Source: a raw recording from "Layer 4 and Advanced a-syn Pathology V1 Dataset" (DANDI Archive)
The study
Alpha-synuclein preformed fibrils, which seed Lewy-like aggregates, were injected into mouse primary visual cortex (V1). Neuronal calcium was then imaged there in vivo, in layer 4 at 3-6 months and in a different mouse line at a later stage of pathology.

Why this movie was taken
It is one of many runs collected to follow V1 activity after injection. This is a spontaneous run, 3 months after injection, in live Scnn1a-Cre:GCaMP8s mouse 1305; the file does not say whether this mouse got fibrils or was a control. Two-photon imaging shows GCaMP8s, targeted mainly to layer 4 excitatory neurons; it brightens when they fire and does not label aggregates. Left: fluorescence, fixed contrast. Right: the same field as dF/F above each pixel's 30th percentile in the clip, black 0% to white +134%; fine speckle is noise and embossed edges are tissue motion. Raw rate 10 Hz, 4 frames averaged, so 0.4 s per movie frame; 150 frames, 0-59.6 s of clip time, from raw frames 1838-2437 of 3000. Frames were rigidly aligned (shifts up to 7 px) and smoothed; bleaching was not corrected. Depth and scale are not recorded, and orientation may be rotated or mirrored.

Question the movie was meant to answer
What activity, if any, do these V1 neurons show during a spontaneous run, and how is it distributed across cells and time?

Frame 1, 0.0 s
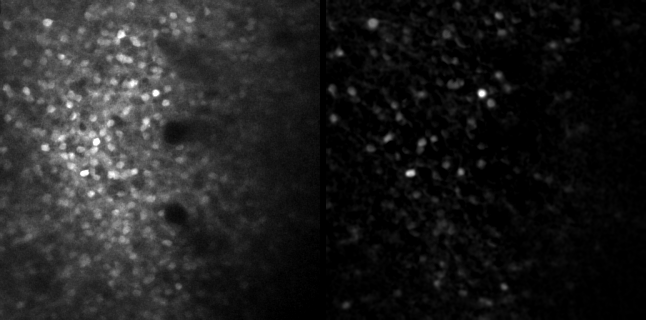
The tissue is primary visual cortex of a living mouse, where excitatory neurons, mainly in layer 4, carry GCaMP8s. These cells normally receive thalamic input from the eye together with dense recurrent input from neighbouring cortex, and pass the result on, largely to layer 2/3. When a neuron spikes, voltage-gated channels admit calcium, GCaMP8s binds it and brightens, then fades over some hundreds of milliseconds as calcium is pumped out; each 0.4 s frame therefore reports recent firing, not single spikes. With no stimulus presented, the run probes what the circuit generates by itself, and whether cells fire alone or together. Alpha-synuclein aggregates could disturb that balance, but this animal's treatment is not given.

Labelled somata pack one side of the field, as expected of small, crowded layer 4 cells. Two round unlabelled gaps are probably blood vessels cut across; the dim flank may reflect overlying vessels, weaker expression or tilted depth.

Activity is already under way and sparse. One soma near the edge of the dense zone and another deeper within it stand far above their own baselines, perhaps a dozen or more are moderately raised, and most are near rest. Resting brightness alone mixes expression with calcium, so dF/F is the better guide to firing.

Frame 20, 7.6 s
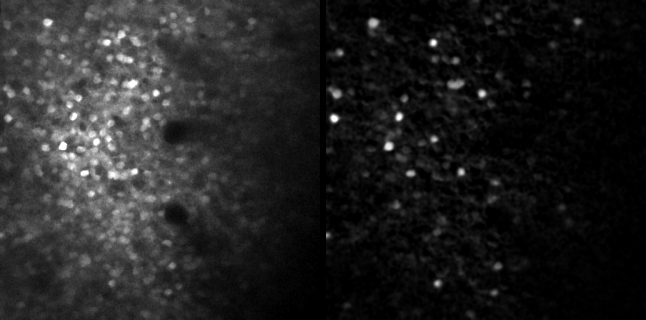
Firing is turning over among separate neurons, and some of the first cells fire a second time. The two strongest cells at the start relaxed first: the one deep in the dense zone roughly halved by 1.6 s and was near baseline by about 3 s, while the one near the vessel faded more slowly and stayed partly raised. Around 5 s, three nearby somata in the dense zone rose within about a second of each other, then diverged: one was nearly back down by 6.4 s, its neighbour stayed bright to 7.6 s, and the third kept climbing.

Between 6.0 and 6.8 s both of the original leaders brightened again, and a soma at the field's edge jumped with them. All three are well separated, so this was probably a shared input or a chance coincidence rather than spread between neighbours.

A signal held for 2 s or more outlasts a single GCaMP8s transient, so the persistent cells were probably firing repeatedly. The different time courses, with most neighbours quiet, argue against tissue movement as the cause. So far activity is sparse, with a few cells rising together and no population-wide burst.

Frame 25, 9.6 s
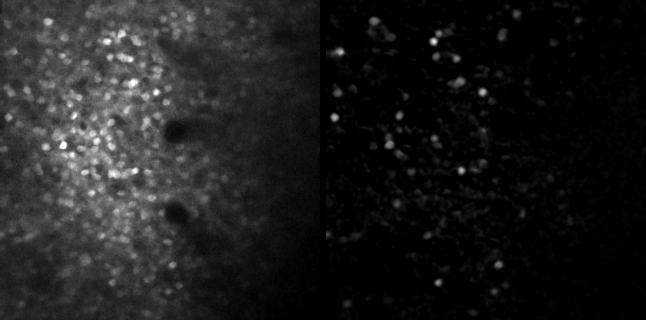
The active group is mostly quieting, with little new firing to replace it. Several dense-zone somata that were bright at 7.6 s decay at their own pace: one dims steadily from about 8 s, while two others hold until 8.8 s and then drop clearly by 9.2-9.6 s. A soma at the field's edge fades more slowly. As spiking stops or slows, calcium is probably being extruded faster than it enters, with each cell's decline set by when its last spikes came. A few cells, including one beside the upper vessel's side of the dense zone, stay raised, so firing there probably continues at a lower rate.

A soma near the field edge brightens by 9.6 s, a modest candidate for new firing. Other faint newcomers are less secure: the tissue shifted around 8.8 s, and ring-shaped or streak-like signals afterwards suggest a changed focal plane, which may also contribute to some of the dimming. No population burst accompanies the shift.

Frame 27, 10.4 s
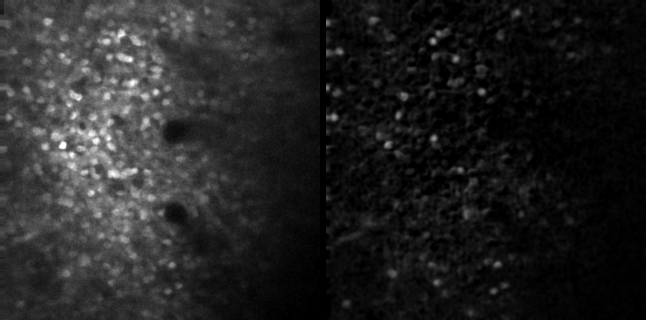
Firing is still winding down, with no population burst replacing it. From 9.6 to 10.0 s many of the raised somata dim, each by a different amount, as expected if they have stopped or slowed spiking and are clearing calcium. One dense-zone cell level with the gap between the two vessels loses about half of its signal by 10.4 s, and two cells in the sparser tissue below fade more gently. Another dense-zone soma, nearer the upper vessel's level, holds almost steady, so it is probably still firing.

At 10.4 s fluorescence lifts by roughly a tenth across the whole field, in quiet somata, in the tissue between them, and in the vessel profiles and the dim flank. Sideways movement can emboss edges but cannot brighten everything at once, so the cause is a shared one: a small axial focus change, which behaving mice commonly produce (PMC7318612), a change in light, or a widespread neuropil signal blurred into the vessels. It is not evidence that individual somata fired together. Two compact somata, one in the upper dense zone and one in the sparse lower region, stand out more at this moment; they may be newly active, but a changed focal plane could also reveal them.

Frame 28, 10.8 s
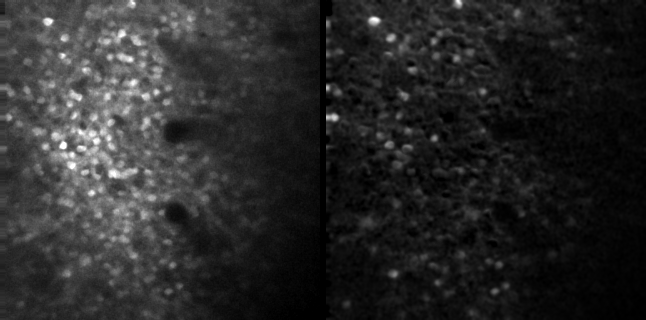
The quietening is interrupted: a few scattered somata brighten within this 0.4 s step, although the tissue has also moved, so not all of the change is firing. The best candidates lie along the upper part of the field. One soma near the corner, already modestly raised at 10.4 s, rises sharply, its neighbour goes from faint to clearly bright, and another appears at the top edge. All three are compact and bright in raw fluorescence too, which fits fresh spiking and calcium entry, though a changed focal plane could also bring a bright cell into view.

Other apparent newcomers in the dense zone are dark-capped or crescent-shaped, so displacement probably explains much of their signal. The general lift is different: the whole field, including the dim flank and the vessel profiles, is now about 15% or more brighter than at 10.0 s, which displacement alone cannot do. A focus or light change, or widespread neuropil calcium, fits better. Meanwhile, several somata bright at 10.4 s dim, including one level with the tissue above the upper vessel. With cells changing in opposite directions and most near rest, this is not a population burst of cell bodies; whether the new signals last will test the firing interpretation.

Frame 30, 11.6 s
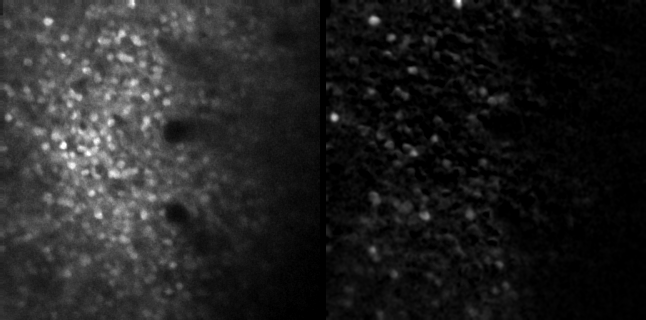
Activity is turning over again, with some cells sustaining their signal while others fall back. The last note's test partly favours firing: the corner soma eases by about a quarter to a third but stays strongly raised, and the top-edge soma peaks at 11.2 s and is still bright at 11.6 s, so both outlast the earlier shift. The corner cell's neighbour fades faster, as it would after a brief bout of spikes, though a passing focus change could look the same.

A few new candidates appear. In the dense zone, a small soma touching an already raised cell brightens at 11.2 s and strengthens by 11.6 s, while a nearby bright cell dims. A soma in the sparser tissue below also appears at 11.2 s and persists. Another, level with the lower vessel, stands out only at 11.6 s, as does a blurred pair beside the upper vessel; these are less secure because embossed edges have returned.

The field-wide lift has eased by about half but not gone, without carrying these cells down with it. Firing remains sparse and staggered.

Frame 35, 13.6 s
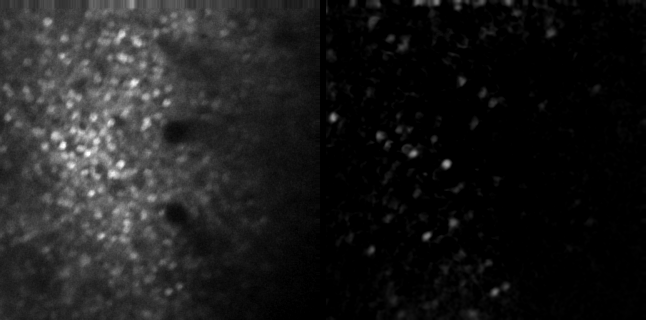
Firing passes to a few new cells while most of the population stays near rest. The clearest is a dense-zone soma, faint until 12.4 s, which climbs in steps through 13.6 s to become the brightest well-defined cell. A rise lasting over 1 s suggests repeated spikes adding calcium faster than it is cleared. Nearer the lower vessel, one soma brightens by 12.4 s and is fading by 13.6 s; a neighbour a few cell widths away follows at 12.8 s and stays raised. Local recurrent input could link them, but one sequence may be coincidence.

The small dense-zone soma that appeared at 11.2 s persists, favouring real firing, whereas several older cells, including the corner soma, decline. The tissue's displacement has been growing and is near its largest now, with smearing at 13.2 s, so some of that decline may be cells slipping out of the plane rather than falling silent.

The field-wide lift recurs at 12.0 s and fades by 12.8 s, so it was a passing shared change rather than local firing. The top-edge soma credited earlier is now less secure, since it lies in a border streaked by alignment.

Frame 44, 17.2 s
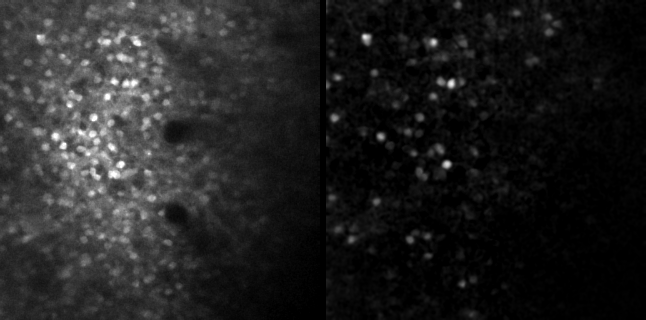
More neurons join the active group, but they start at different times rather than as a single burst. One soma in the dense zone, level with the upper vessel and modestly raised at 13.6 s, is very bright by 14.4 s, holds until about 16.0 s and then fades, probably a sustained bout of spiking. Higher up, another appears at 15.2 s and is nearly gone by 16.8 s, closer to a brief bout. An upper dense-zone soma that had been bright until about 10 s is strong again from 15.2 s; the tissue had been displaced in between, so its gap may be partly lost focus. The soma that led at 13.6 s falls back by 14.4 s, then climbs again to 17.2 s, so it probably resumed firing.

Above the upper vessel's level, a pair of touching somata rises from 14.8 s and a third joins by 16.8 s; the middle cell keeps strengthening while one flanking cell fades. Shared input or recurrent excitation could recruit them, though light spilling between neighbours may exaggerate the link. A soma nearer the corner strengthens from 16.0 s.

Tissue movement adds streaks at 14.0 and 16.0 s, but these compact signals persist beyond it. The faint diffuse lift at 17.2 s could be neuropil activity or a residual focus change.

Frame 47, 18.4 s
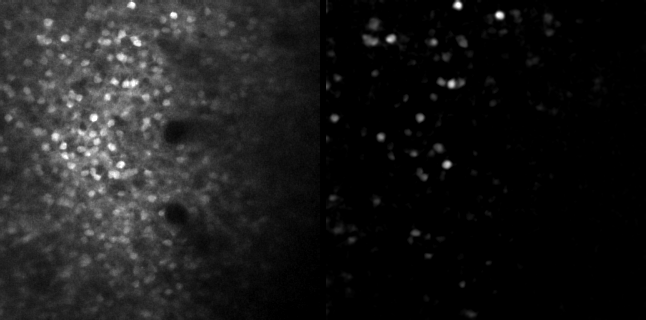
Firing picks up in a few scattered cells along the upper field while the rest of the population settles. A soma at the top edge, faint at 17.2 s, jumps within 0.4 s and stays bright through 18.4 s. Two others, one nearer the corner and one farther along the top, follow at 18.0 s and strengthen. All three are compact and bright in raw fluorescence with little embossing, so fresh spiking is likelier than displacement. Shared input could explain the close timing, but they are well separated and many intervening cells stay quiet.

In the dense zone, a soma level with the upper vessel rises to 18.0 s, then eases. The middle cell of the trio and the former leader nearer the lower vessel remain bright, probably firing repeatedly, while the bright corner soma fades from 17.6 s.

The diffuse lift disappears by 18.4 s without the sustained somata vanishing. It was therefore transient, though whether it was neuropil activity or a focus change remains unresolved.

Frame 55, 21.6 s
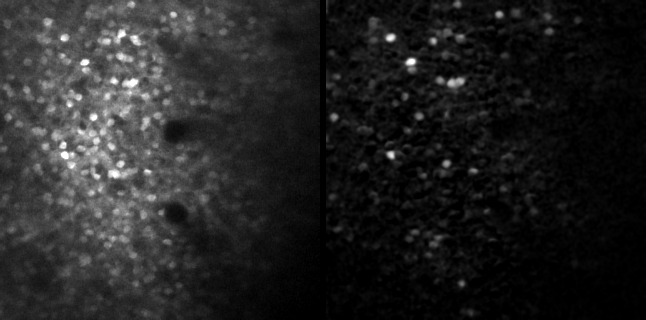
Firing passes to two new dense-zone neurons while several earlier cells wind down. The first, at a level between the two vessels, is near rest at 18.8 s, bright by 19.6 s and still raised at 21.6 s. The second, in the upper dense zone, builds from a faint signal at 20.0 s to become the brightest cell at 21.6 s, probably because repeated spikes add calcium faster than it is cleared. They are well separated and start at different times, so neither looks like part of a shared burst.

In the trio, one flanking cell recovers to match the middle one by 19.6 s, and both stay bright, suggesting continued firing. The former leader nearer the lower vessel holds until about 20.0 s and then fades, as do the top-edge soma and, more slowly, the cell farther along the top. The cell nearer the corner stays strong.

Fine texture across the tissue from 19.6 s, embossed by 21.2 s, points to movement, so the small, faint newcomers are insecure.

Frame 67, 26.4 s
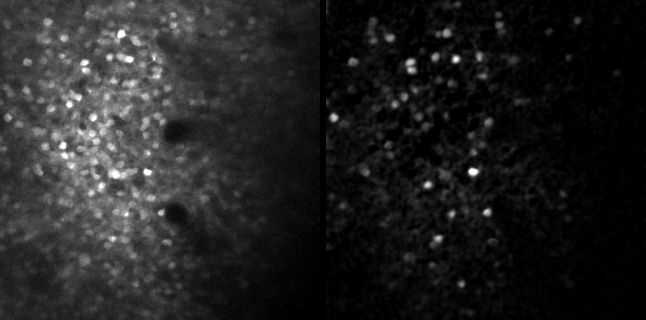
The active group changes substantially, and around 24.0 s several neurons switch on closer together than in most earlier turnovers. A soma at a level between the two vessels, only moderately raised until 23.2 s, is very bright by 24.0 s and stays so to 26.4 s, so it is probably firing repeatedly. By 24.0 s other somata have risen too, including one touching the lower vessel's flank, one in the dense zone nearby and one in the sparse tissue below; most persist. Shared input could recruit them. A faint diffuse lift peaks just before, at 23.6 s, and then subsides while these cells stay bright, so it does not account for them, although a lasting focus change could still reveal some.

Other onsets remain staggered: the field-edge soma strengthens from 22.4 s, one dense-zone cell peaks at 24.8 s and fades, and another, higher up, climbs through 26.4 s. The trio fades, and the 21.6 s leader dims while its touching neighbour strengthens. With most cells still near rest, this is a loose cluster of activity, not a population burst.

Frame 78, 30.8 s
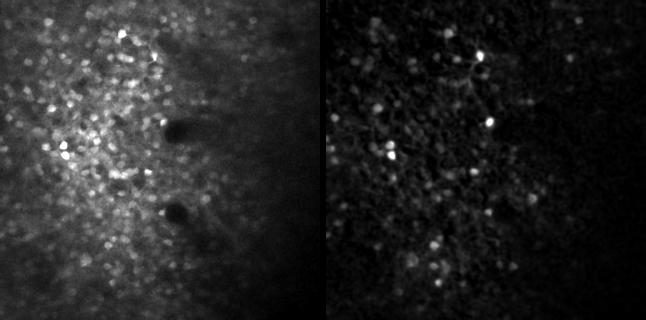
Activity hands over again, with adjacent cells firing together this time. Two neighbouring dense-zone somata, faint at 27.2 s, rise together by 28.4 s, are very bright by 28.8 s and remain so at 30.8 s. That probably means sustained spiking driven by shared or mutual input, though light spilling between them may exaggerate their similarity. Another dense-zone soma rises alongside them but peaks by about 28.8 s and eases.

Later, the soma touching the upper vessel brightens by 30.0 s and strengthens, while one at the upper margin of the dense zone jumps by 30.4 s. Fine branching processes become visible below that soma at 30.8 s; they may be its dendrites carrying calcium, but a focus change could also have exposed them.

The 26.4 s leader and the cell on the lower vessel's flank fade gradually, so their bouts are probably ending. The broad textured lift that began at 27.6 s subsides by 30.0 s while the pair persists, so it does not explain the pair.

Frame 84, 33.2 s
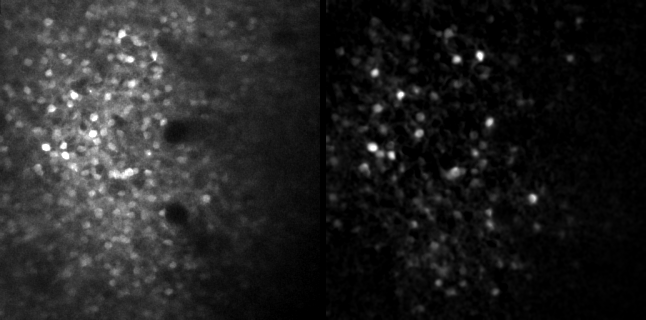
The dense-zone pair splits as firing passes to a neighbour. One partner has lost over a third of its signal by 32.0 s and more than half by 32.8 s, while the other stays close to its peak through 33.2 s and is probably still firing. They were probably recruited together, but one stopped much earlier, which also argues against light spill as the main link. A soma just beside them rises at 31.6 s, is very bright by 32.0 s and stays so, perhaps through shared local input.

Onsets elsewhere are staggered: one dense-zone cell builds from 31.6 to 32.8 s, another strengthens from 32.8 s, and a soma beyond the lower vessel is strongest at 33.2 s. A cell below the upper vessel flares at 31.6 s and soon dims, as after a brief bout. The upper-margin soma stays bright while the upper-vessel cell eases and the sparse lower cells fade.

The branching processes last to 31.6 s and fade from 32.0 s, although the upper-margin soma remains bright and a stub leaving it is still visible in raw fluorescence. They join that soma, so they are probably its dendrites. Their calcium may have fallen before the soma's, but a small tissue shift at 32.0 s could also have hidden them.

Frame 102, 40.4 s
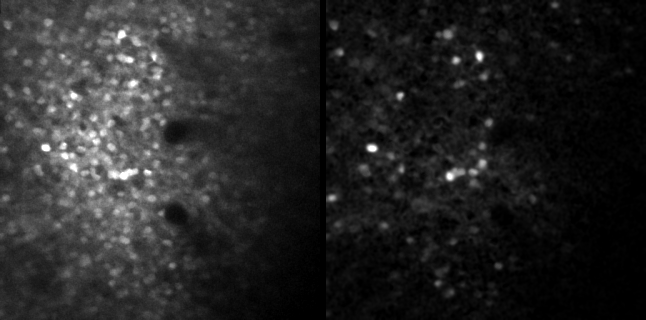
Firing shifts along the vessel-side margin of the dense zone in staggered bouts. The soma touching the upper vessel is strongest around 34.4 s and then fades. One just below it is clearly raised by 35.6 s, and another nearer the gap between the vessels by 38.0 s. A tight row of somata beside these brightens by 39.2 s, with one end very bright from 40.0 s. Local recurrent excitation could pass activity along, but steps of a second or more are far slower than synaptic relay, so separate bouts or chance fit as well.

Deeper in the dense zone, one soma weakens and then strengthens by 37.6-39.2 s, probably resuming spiking, while its neighbour, the longer-lasting partner of the earlier pair, fades after about 35.6 s. The upper-margin soma also weakens, to 38.8 s, and recovers by 40.0 s.

The fine processes reappear at 34.4 s along the same path, again joining the upper-margin soma. Their return in one place, attached to a strongly active cell, favours dendritic calcium. The diffuse lifts at 34.4 and 40.4 s reach across the field and could be neuropil activity or focus change.

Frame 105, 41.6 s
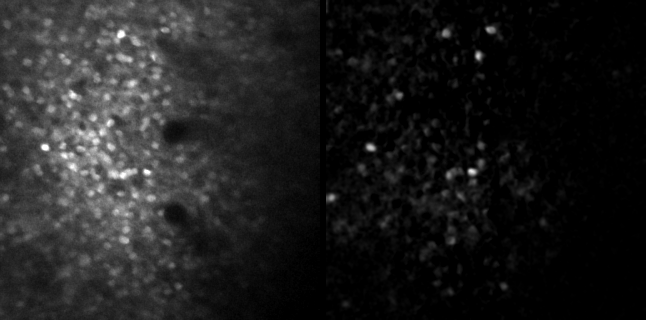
Firing passes from one end of the tight row of somata to a cell at the other end. The soma that led at 40.4 s dims over the next 1.2 s, while the one nearest the gap between the vessels, only moderately raised before, jumps by 40.8 s and stays bright to 41.6 s. The first has probably stopped or slowed spiking as the second began. Local excitation could connect them, but the cells between them only fade, so there is no sign of activity travelling cell by cell along the row.

The strong deep dense-zone soma and the upper-margin soma hold until about 41.2 s and then ease, while several weaker cells nearly disappear. Near the top edge, another soma, faint at 40.8–41.2 s, becomes bright at 41.6 s, also in raw fluorescence, so it is probably newly firing.

At 41.6 s, the upper tissue darkens while blurred signals appear lower down. Tissue movement or tilt probably explains this pattern, and may exaggerate the late fading.

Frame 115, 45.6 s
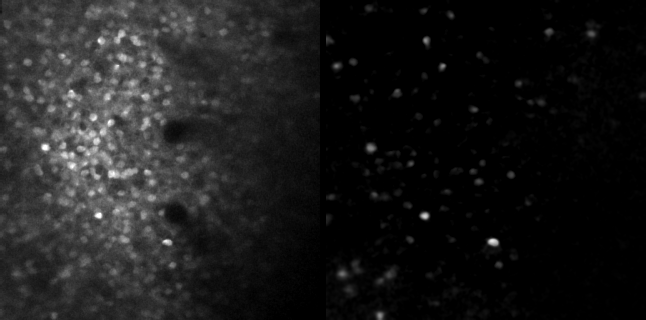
Firing passes to two new neurons near the level of the lower vessel while the previous leaders wind down. The first, in the dense zone, is near rest at 42.4 s, rising at 42.8 s, at full brightness by 43.2 s and still strong at 45.6 s; the second, just below the lower vessel, builds from a faint signal at about 44 s to become the brightest by 45.6 s. The abrupt onset probably reflects a quick burst kept up by further spikes, the gradual one spikes accumulating calcium. Their separation and offset suggest separate bouts.

The cell that led the row at 41.6 s holds to 42.8 s and is low by 44.4 s, and the deep dense-zone soma eases slowly. The top-edge newcomer is already weaker by 42.4 s, so its bout was brief or the movement exaggerated it. An upper dense-zone soma is bright by 44.4-44.8 s and then eases.

The diffuse lift at 42.8-43.6 s clears by 45.6 s, leaving many faint somata but no population burst. The tissue moves again, smearing the cells at 45.2 s, so the faint ones are insecure; blurred signals in the lower corner and dim flank may be out-of-focus cells.

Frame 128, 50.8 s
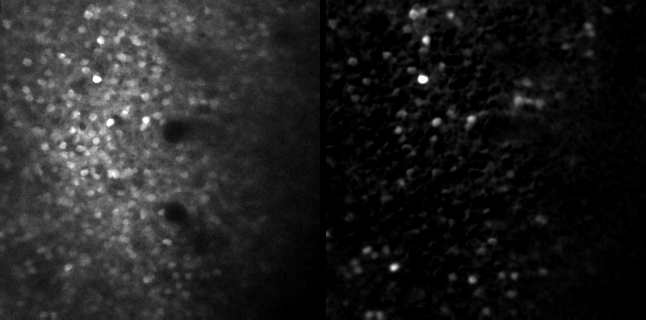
The whole field dims and recovers, and as it does a few separated neurons start firing strongly. From 46.0 to 47.6 s fluorescence falls about 20% below its usual level everywhere: in quiet somata, the tissue between them, the dim flank and the vessel profiles, and cells stay sharp. Cells falling silent would not lower resting cells and vessels alike, so the near-blackout in dF/F is mainly a shared loss of signal, probably light or focus after the 45.2 s movement; a drop in neuropil calcium may add to it. Relative to this background, the two leaders near the lower vessel fade gradually over about 2 s, as calcium clears.

New firing is selective. By 48.4 s, within about 0.8 s of brightness returning, an upper dense-zone soma goes from faint to very bright, and it stays so to 50.8 s, probably through repeated spiking. One in the sparse lower tissue rises beside it and is bright by 49.2 s. The upper soma's neighbour toward the top edge, never fully quiet, strengthens to 49.2 s, and a soma near the upper vessel's level persists from 48.0 s. Shared input could link these onsets, but most cells between stay low. Quiet tissue now looks slightly different from before 42 s, so the focal plane has probably shifted and may favour some newcomers.

A soma a cell width from the upper vessel, not the one touching it that fired around 31-34 s, strengthens by 50.8 s, though embossed texture has grown. The blurred signal beyond that vessel probably reflects movement or out-of-focus cells.

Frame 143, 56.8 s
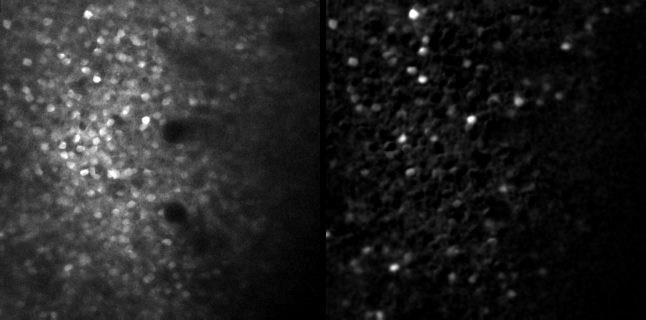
A few neurons keep firing for many seconds while others take over around them. The upper dense-zone leader stays very bright until about 56.0 s and only then begins to ease, and the lower sparse-tissue soma stays raised throughout. Signals this long need repeated spiking. The cell toward the top edge from the leader fades by 56.0 s as a soma between them, faint until 53.6 s, rises by 54.8 s and brightens further. Local input could link these neighbours, but independent bouts fit as well.

Other cells follow their own timing. The soma a cell width from the upper vessel strengthens by 56.0 s, a top-edge soma brightens, dips at 54.8 s and recovers, and a deeper dense-zone cell flares only at 56.8 s. The cell near the upper vessel's level fades by 53.6 s.

Beyond that vessel, the blurred signal sharpens into a persistent compact soma, so a neuron there is probably active and movement alone is a poorer explanation than I suggested. Most cells remain near rest, with no population burst.

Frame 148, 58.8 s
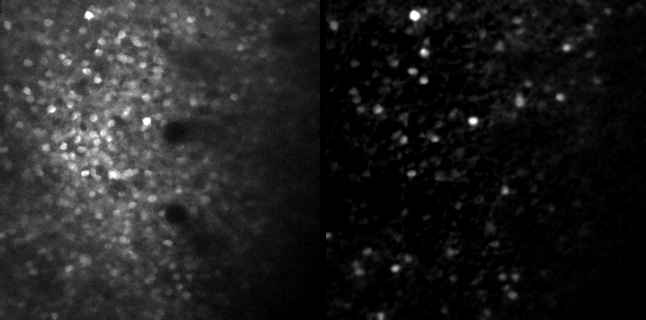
A few neurons continue firing as others start and stop independently, so activity stays sparse to the end of the clip. The soma a cell width from the upper vessel becomes very bright by 58.0 s and holds, and the top-edge soma stays strong throughout, both probably spiking repeatedly. The vessel-side cell's dip at 57.2 s, with a smeared outline, looks like tissue movement rather than a pause.

The deeper dense-zone cell that flared at 56.8 s holds until about 57.6 s and then fades, as calcium clears after a short bout. The former upper leader keeps easing, while its close neighbour strengthens to 58.0 s and then weakens. Two separated somata, one in the dense zone and one beyond the upper vessel, brighten by 58.4 s and persist in raw fluorescence as well, making fresh firing likely.

The embossed texture subsides without silencing these cells. Across the sampled clip, individual bouts, occasionally shared by neighbours, dominate over population bursts; without treatment information, none of this can be attributed to alpha-synuclein.

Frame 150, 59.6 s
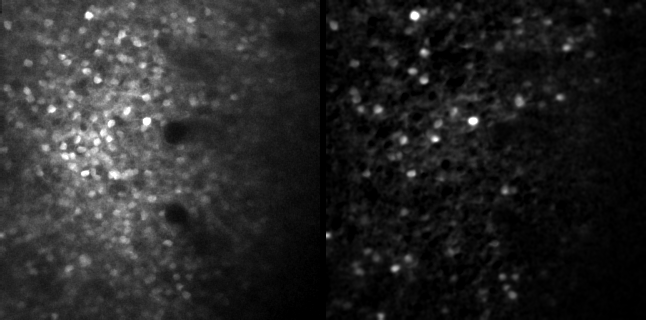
Most of the active neurons keep firing as the clip ends, and a small dense-zone group beside the upper vessel joins them. The soma a cell width from that vessel and the one at the top edge stay very bright, so their spiking probably continues. Nearer the middle of the dense zone, a moderately raised soma brightens by 59.2 s and strengthens to 59.6 s, and two neighbours between it and the vessel-side cell strengthen by 59.6 s. Shared local input could recruit these three, but two frames are too few to tell a bout from a focus change. Beyond the upper vessel, two separated somata hold level or ease slightly.

A diffuse lift of 5-10% also grows across the field, in the flank and vessel profiles as well as between the cells. Many round spots stay dark against it, mostly labelled somata at or just below their own baselines, several of them brighter earlier in the clip. Neuropil calcium, from the surrounding dendrites and axons, could rise like this while those cell bodies stay quiet, but a shared light or focus change fits as well, since quiet somata brightened almost as much as the tissue around them. The clip ends before its persistence can be tested. Even so, there is no population-wide somatic burst.

